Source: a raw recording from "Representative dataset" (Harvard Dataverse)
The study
The authors use single-molecule FRET to follow the distance between the extracellular GAIN domain and the seven-transmembrane domain of the full-length adhesion GPCR ADGRL3. The dataset has one field for each of four conditions: wild type or the S810L/E811Q mutant, each with or without the antibody fragment LK1.

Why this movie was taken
It is the wild-type field without LK1. There are no cells: receptors made in HEK293T cells, labelled with Cy3 and Cy5 and extracted in detergent, are tethered to glass and imaged by TIRF. An isolated spot is usually one receptor; not all carry both dyes. Green is Cy3 (donor), magenta Cy5 (acceptor), white both. Illumination, inferred from brightness: donor laser 0-51.3 s (more magenta relative to green means higher FRET, dyes closer); dark 51.3-52.4 s; then direct acceptor excitation, when magenta marks only unbleached Cy5, not FRET. Bleaching or blinking can also change or remove spots. Each of 258 frames averages 12 raw frames, 0.36 s apart (30 ms exposure assumed), hiding faster changes. Central crop enlarged 2x, smoothed, background-subtracted, with fixed contrast; bright spots clip. No scale.

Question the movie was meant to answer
How do donor and acceptor signals from individual wild-type receptors behave over time, and what do they indicate about the distance between the two domains?

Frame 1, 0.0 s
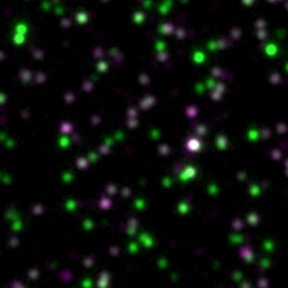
ADGRL3 is an adhesion GPCR found at synapses, where its long extracellular region binds partners on neighbouring cells. Its GAIN domain sits between the adhesion modules and the seven-transmembrane domain and holds the tethered agonist, a peptide that is thought to activate the transmembrane domain when exposed; structures show it docked there in several adhesion GPCRs, ADGRL3 included (PMC9902482). How the GAIN domain sits over the transmembrane domain may therefore affect signalling. Here, individual wild-type receptors in detergent, without LK1, carry dyes that report this separation: an excited Cy3 passes energy to Cy5 when the two domains are close.

At the start the receptors are not uniform. About two fifths of the spots emit modestly from both dyes, consistent with intermediate energy transfer. A few are dominated by Cy5; their domains could be closer together, but the three brightest carry about twice the signal of a typical mixed spot, so several acceptors on one site are at least as likely. More than a third show almost only Cy3, often more brightly than the mixed spots, as expected for a donor that is not losing energy to an acceptor. These could be receptors with widely separated domains, but also receptors lacking an active Cy5; direct acceptor excitation later can show whether Cy5 is still present. The one exceptionally bright spot with both dyes is probably several receptors or extra labels. A single frame cannot show whether these differences are stable or whether receptors switch between them.

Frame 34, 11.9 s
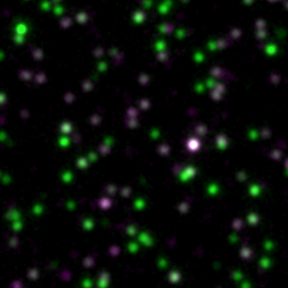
Most receptors that carry both dyes keep nearly the same donor-acceptor balance over these 12 s, so the GAIN-transmembrane separation looks largely stable; motion faster than 0.36 s would be averaged away. One isolated mixed receptor breaks the pattern: for about 1 s around 10.4 s its Cy5 nearly doubles while its Cy3 halves, and both then return. Opposite, reversible changes are what a brief approach of the two domains should produce, although a change in dye behaviour could look similar.

The other clear changes look photophysical. Several mixed spots abruptly lose Cy5 while Cy3 brightens, as expected when the acceptor bleaches or goes dark and stops draining the donor. One member of a close pair becomes Cy3-only by 5.8 s and has vanished by 10.1 s, consistent with acceptor loss followed by donor bleaching. These receptors were transferring energy beforehand, so a Cy3-only spot need not mean separated domains. One dim, nearly Cy3-only spot brightens in both dyes together by 8.6 s; a recovered donor or a newly attached receptor explains that better than a distance change.

One Cy5-dominated spot becomes mixed by 7.9 s and stays so: its domains may have moved apart, but it started about twice as bright as a typical mixed spot, so loss of one of several acceptors is likelier. Another fades to a faint Cy5 remnant without Cy3 rising, which suggests donor loss rather than domain opening.

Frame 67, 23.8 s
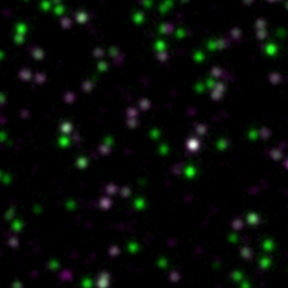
One receptor moves while most stay put. The isolated mixed receptor that jumped near 10.4 s does so again at 13.7-14.0 and 17.3-18.0 s, and more weakly near 23.4 s: each time Cy5 rises and Cy3 falls, the Cy5 share of its signal (uncorrected) goes from about 0.6 to 0.85 in the two strong cases, and it returns. Repeated return to the same levels fits brief approach of the GAIN and transmembrane domains, though dye reorientation cannot be excluded. The other receptors that still carry both dyes mostly hold their balance.

Dye loss meanwhile thins the population. One mixed spot becomes Cy3-only by 13.7 s and another by 19.8 s. A third does so by 15.8 s and is gone by 23.8 s, giving the acceptor-then-donor sequence again. Several Cy3-only spots vanish, and a few mixed ones lose both signals together, as expected when the donor bleaches first: without it, Cy5 receives almost no excitation, even if intact.

In one touching pair, a Cy3-rich member drops most of its Cy5 and regains it, back by 15.8 s after similar brief dips earlier; switching between the same two levels points to an acceptor blinking. A bright Cy5-rich spot loses some Cy5 in the last second with little change in Cy3, so one of several acceptors probably went dark. The exceptionally bright spot also loses Cy5 relative to Cy3, fitting multiple labels.

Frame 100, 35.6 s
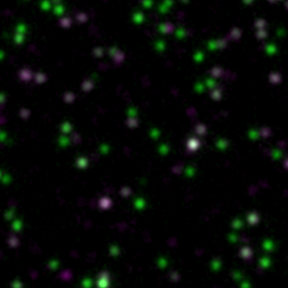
Acceptor loss still dominates, and receptors that keep both dyes mostly hold their donor-acceptor balance, so little slow GAIN-transmembrane movement is evident. The isolated receptor that had made brief excursions towards Cy5 makes no clear one after about 25 s. At least four mixed receptors become essentially Cy3-only by 29.5 s and remain so. Another loses Cy5 by 27.7 s and disappears by 33.8 s, repeating the acceptor-then-donor order.

Donor changes explain others. Two bright Cy3-only spots fall abruptly to dimmer, persistent levels, so they probably contained more than one donor. A bright Cy3-rich spot becomes dimmer and more Cy5-rich by 27.7 s while keeping its Cy5. That raises its apparent FRET, but losing an extra donor explains it better than domain approach. A barely visible Cy3-only spot brightens about sixfold near 25 s, as if its donor left a dim state.

Blinking accounts for two spots that could be mistaken for motion. The bright Cy5-rich neighbour of the receptor lost by 33.8 s regains its Cy5 by 24.8 s, ending a dip of under 2 s during which Cy3 barely changed; one of several acceptors probably went dark and recovered. A crowded spot loses most of its Cy5 from about 26 to 28 s and regains it. It then looks Cy3-rich from 33 s because Cy3 rises while Cy5 holds, probably a further donor switching on.

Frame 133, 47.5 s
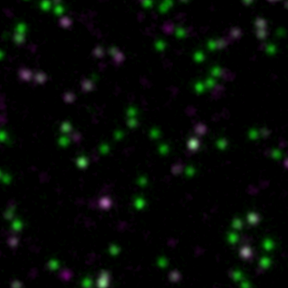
Most surviving dual-labelled receptors still keep their donor-acceptor balance, so persistent GAIN-transmembrane rearrangement remains uncommon at this resolution. Two mixed receptors become Cy3-only, by 36.7 and 37.4 s, as expected when acceptor loss unquenches the donor, while a mixed neighbour of the first drops to a faint Cy5 remnant, indicating donor loss. Other mixed spots disappear without an evident Cy3-only phase.

Donors also switch on. A Cy3-only spot appears by 41.4 s at exactly the site of one that had gone dark near 3 s, and a nearby faint one brightens by then; neither shows matching Cy5 loss. The first is therefore best read as a donor returning after about 38 s in a dark state, so disappearance of Cy3 does not always mean bleaching, and neither change reports domain separation.

The exceptionally bright spot loses relative Cy5 by 37.4 s, is Cy5-rich for about a second near 45.4 s, then reverts by 47.5 s. This reversibility argues against acceptor bleaching alone and favours blinking among several labels, with motion unresolved. Its neighbour looks more Cy5-rich by 45.4 s, but only because Cy3 fades while Cy5 holds; closer domains should raise Cy5, so altered donor behaviour is likelier.

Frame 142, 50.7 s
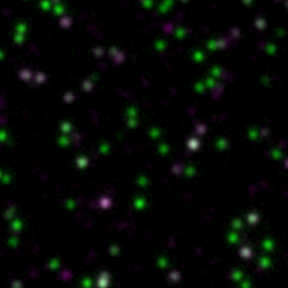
As the donor-excitation period nears its end, most surviving dual-labelled receptors still show no persistent change in GAIN-transmembrane separation, and dye loss continues. One mixed receptor turns essentially Cy3-only only by 50.7 s, its Cy3 about doubling as Cy5 disappears, as expected when the acceptor bleaches or goes dark. One member of a close mixed pair loses both signals by 48.9 s without an evident Cy3-only phase, so its donor probably failed first.

Donors are also blinking slowly. A Cy3-only spot appears by 50.4 s at a site that had emitted Cy3 until about 27 s, so a donor has returned from a long dark state rather than a domain opening. The donor that came back near 41 s goes dark again by 50.7 s.

A Cy3-rich spot dims and looks more balanced by 50.4 s, but its Cy5 does not rise, which fits donor dimming better than domain approach; only the last moments record it. The exceptionally bright spot regains relative Cy5 by 50.4 s, further supporting blinking among several labels.

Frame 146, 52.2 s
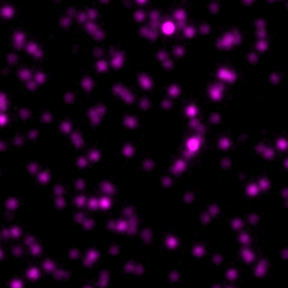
The receptors are now being tested for surviving Cy5 rather than for domain separation: all dim together by 51.1 s as donor excitation ends, so that fall is not a FRET change. By 52.2 s Cy5 is excited directly.

The test supports the earlier readings of dye loss. Only 4 of 38 Cy3-only spots coincide with a Cy5 spot, little above the two or so expected by chance, so their lack of FRET is best explained by a bleached, dark or missing acceptor, not by widely separated domains. The receptor that turned Cy3-only in the last second has no detectable Cy5 left, and the same is true of several that did so earlier, whereas several mixed receptors that had lost both signals together do show Cy5, as donor failure predicts. The spots that emitted from both dyes mostly show Cy5 at the same place, confirming that they carried working acceptors.

The four Cy3-dominated spots that retain Cy5, one of them in a close pair, had all emitted from both dyes earlier and then lost Cy5 abruptly. They are therefore candidates for a change to larger GAIN-transmembrane separation, but a second acceptor, recovery from a dark state or chance overlap fits as well.

Many Cy5 spots appear where no Cy3 was evident, probably acceptor-only receptors or ones whose donor had bleached. The exceptionally bright spot stays very bright, consistent with several acceptors.

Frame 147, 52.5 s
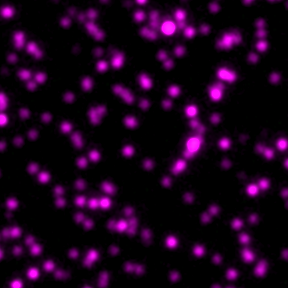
The receptors show no sign of a molecular change here. Nearly all the Cy5 spots brighten together without moving, which separate receptors would not do by changing shape or recovering dyes independently. The 52.2 s image probably averaged some darkness with the start of direct acceptor excitation, and this one is fully lit. Because Cy5 no longer depends on energy from Cy3, the rise says nothing about the GAIN-transmembrane distance.

The fuller exposure makes the acceptor count more reliable. The same receptors reappear and a few faint spots become clearer, but no strong new Cy5 spot emerges. This supports the earlier conclusion that most isolated Cy3-only receptors lacked a working acceptor rather than having widely separated domains. No clear acceptor loss is visible over this short step. Brightness still differs between spots, probably reflecting several acceptors or overlapping receptors in the brightest ones, along with uneven excitation or dye behaviour.

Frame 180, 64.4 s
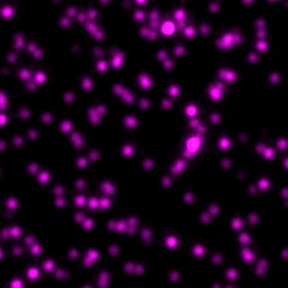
Most surviving acceptors keep emitting throughout these 12 s of direct excitation, so most Cy5 dyes on these receptors are stable on this timescale. Cy5 no longer reports the GAIN-transmembrane distance, and the changes that do occur fit dye behaviour.

Several spots fall to dimmer levels that persist rather than going dark. The brighter member of one isolated close pair holds its level until 58.3 s, drops by 60.5 s and is only a faint remnant by 64.4 s. This suggests successive loss of more than one acceptor, from a multiply labelled receptor or from overlapping ones. Another spot dims by 60.5 s and keeps about half its signal. Such losses strengthen the earlier alternative that some Cy5-rich spots became balanced by losing one of several acceptors, not by domain opening.

A few spots move the other way: one in a trio brightens by 60.5 s, and a faint one in a cluster is clearly stronger by 64.4 s. Acceptors probably recovered from dark or dim states, though new surface attachment is possible.

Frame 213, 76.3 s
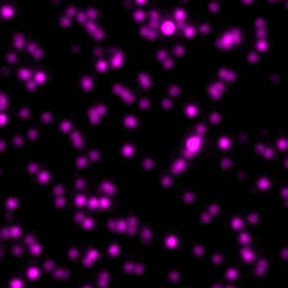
Acceptor loss continues in discrete events, about eight of twelve clear ones falling between 67 and 71 s, while most Cy5 dyes keep emitting under direct excitation. An isolated receptor falls to a trace by 66.2 s and stays there, as does what was left of a dimming one beside a brighter neighbour. The receptor that had made brief opposite swings of Cy5 and Cy3 under donor excitation loses its Cy5 in one step by 68.4 s, as expected for a single acceptor, so those swings were not several acceptors blinking. One member of the chain above the brightest cluster disappears by 70.5 s.

Other spots step down and then hold: an isolated one by 68.8 s, one near a dim neighbour by 70.5 s, and the brighter member of a touching pair by 74.1 s. The typical step equals the brightness of the commonest dim spots, so that level probably represents one Cy5 and the brighter level about two. If either dye can attach at both labelling sites, single receptors could carry two acceptors, though overlapping receptors would look similar.

One isolated dim spot roughly doubles by 67 s and stays bright. At this site FRET to Cy5 had dropped abruptly near 28 s, so an acceptor probably recovered from a long dark state. None of these changes measures GAIN-transmembrane distance.

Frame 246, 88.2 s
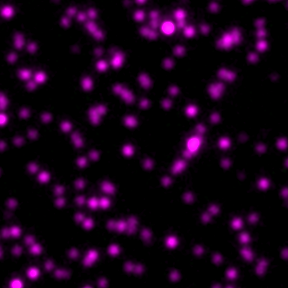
Acceptors keep failing one at a time, while most surviving Cy5 dyes hold a steady signal under direct excitation. In a close pair on the side nearest the large bright cluster's chain, the brighter member vanishes by 80.3 s; it had already halved near 73 s, so two acceptors at this site failed about 6 s apart. One of a trio beneath the brightest receptor spot goes by 82.1 s, as does one part of an elongated spot. In each case the neighbour keeps about its former level, as expected if each dye bleaches or goes dark independently.

Other losses are partial. The end member of a bright row drops by 82.1 s to a dim level that then holds, and an isolated spot does the same only by 88.2 s. Both end near the level of many dim spots, again suggesting two acceptors reduced to one, on one receptor or two overlapping ones.

A few acceptors come back. One bright spot loses about half its Cy5 near 81 s and regains it by 85 s, and a faint one at the field's edge lights up for about 3 s from 79 s before going dark for good. Some Cy5 losses are therefore dark states, although lasting loss remains commoner than recovery. None of this reports GAIN-transmembrane distance.

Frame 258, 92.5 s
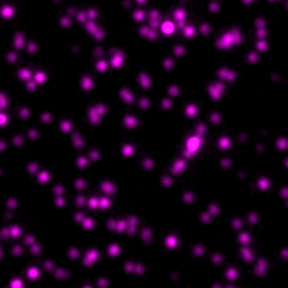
Acceptors keep failing one by one up to the end of the recording, but most Cy5 dyes still emit. The bright member at the head of a descending row falls by 88.9 s to a dim level that then holds, again as if two acceptors became one. One part of an elongated spot disappears by 91.1 s while its neighbour persists. Two isolated dim receptors fall to traces, one only by 92.5 s, too late to separate bleaching from a dark state. One of a trio brightens only around 89.6 s, probably a brief blink, and no acceptor clearly recovers for good.

None of these changes measures GAIN-transmembrane distance. Taken together, the movie suggests that wild-type receptors with one working acceptor mostly sit at similar intermediate energy transfer, with Cy5 giving roughly half to two thirds of the uncorrected signal, and hold it for seconds. The strongly Cy5-dominated or Cy3-rich spots mostly reflect extra or missing dyes. One isolated receptor is the clear exception, switching briefly and reversibly to higher transfer several times in the first 25 s. Most other abrupt changes are explained by dyes. Faster motion could be averaged away, and a few low-FRET candidates remain uncertain.

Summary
ADGRL3's GAIN domain holds a tethered agonist above the transmembrane domain, so their arrangement may influence signalling. Cy3 transfers energy to Cy5 when these domains are close. At 0.0 s, many wild-type receptors showed intermediate transfer, a few were Cy5-dominated, and many emitted only Cy3. From 0 to 51 s, most dual-labelled receptors kept their donor-acceptor balance until a dye failed. One isolated receptor instead jumped briefly to higher transfer near 10.4, 13.9 and 17.6 s and returned each time. Acceptor loss left brighter Cy3-only receptors (for example by 5.8, 19.8, 29.5 and 50.7 s), and donor loss removed both signals or left a faint Cy5 remnant. Donors reappeared at 41.4 and 50 s at sites dark for about 38 and 23 s, and reversible Cy5 changes also showed blinking. Direct excitation from 52.2 s revealed matching Cy5 on most surviving mixed receptors but on only 4 of 38 Cy3-only ones. One Cy5-dominated receptor, reduced to a faint remnant by about 10 s, still had bright Cy5, confirming donor loss. Acceptors then dimmed or vanished in roughly equal steps to 92.5 s, with a few recoveries.

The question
Partly. Frames from 0.0 to 50.7 s suggest that individual receptors mostly hold one intermediate domain separation for seconds. Among mixed receptors with one working acceptor, Cy5 gave about half to two thirds of the uncorrected signal. One receptor shows the stability well: its Cy5 share stayed near 0.60 throughout, and at 52.2 s it had the Cy5 level of a single acceptor. The brightest Cy5-dominated spots carried about two or three acceptors, so they do not demonstrate closer domains. The 52.2 s frame shows that most Cy3-only receptors lacked a working acceptor and so do not demonstrate wide separation. Absolute distances, low-FRET numbers and motion faster than 0.36 s remain unresolved. Unaveraged, corrected single-receptor traces are needed.

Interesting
1. One receptor may be caught moving. In an isolated spot Cy5 rose and Cy3 fell together for about 1 s at a time, taking the Cy5 share from about 0.6 to 0.85, with weaker swings near 23 s and none clear after 25 s. Its Cy5 later vanished in one step by 68.4 s, as for a single acceptor. Brief domain approach fits; moderate confidence in the change, low in the cause, because dye reorientation or quenching could mimic it. Unaveraged traces, swapped dyes and anisotropy would test it.

2. Two receptors lost FRET yet later showed Cy5. One, beside a steady mixed receptor, went from mixed to Cy3-only in one step near 25 s. The other, in a close pair, went from Cy5-dominated to Cy3-rich in steps. Both sites had about two acceptors' worth of Cy5 after 52.2 s. Domain opening is possible, but acceptor recovery, several acceptors or overlap also fit; low confidence. Fragment loss is a further, speculative route for spots left without Cy5: ADGRL3 self-cleaves in its GAIN domain, although the fragments normally stay tightly associated (PMC9902482). Alternating excitation and a cleavage-deficient receptor would separate these.

3. Receptors may differ modestly but persistently. One with a single acceptor held a Cy5 share near 0.60 and another near 0.50 for 50 s. This could reflect slowly exchanging conformations or dye environment; moderate confidence in the difference, low in the cause. A dim, nearly Cy5-only spot should not be counted: it showed no measurable Cy3, and under direct excitation gave only about half a single Cy5, so an impurity is at least as likely as very close domains.

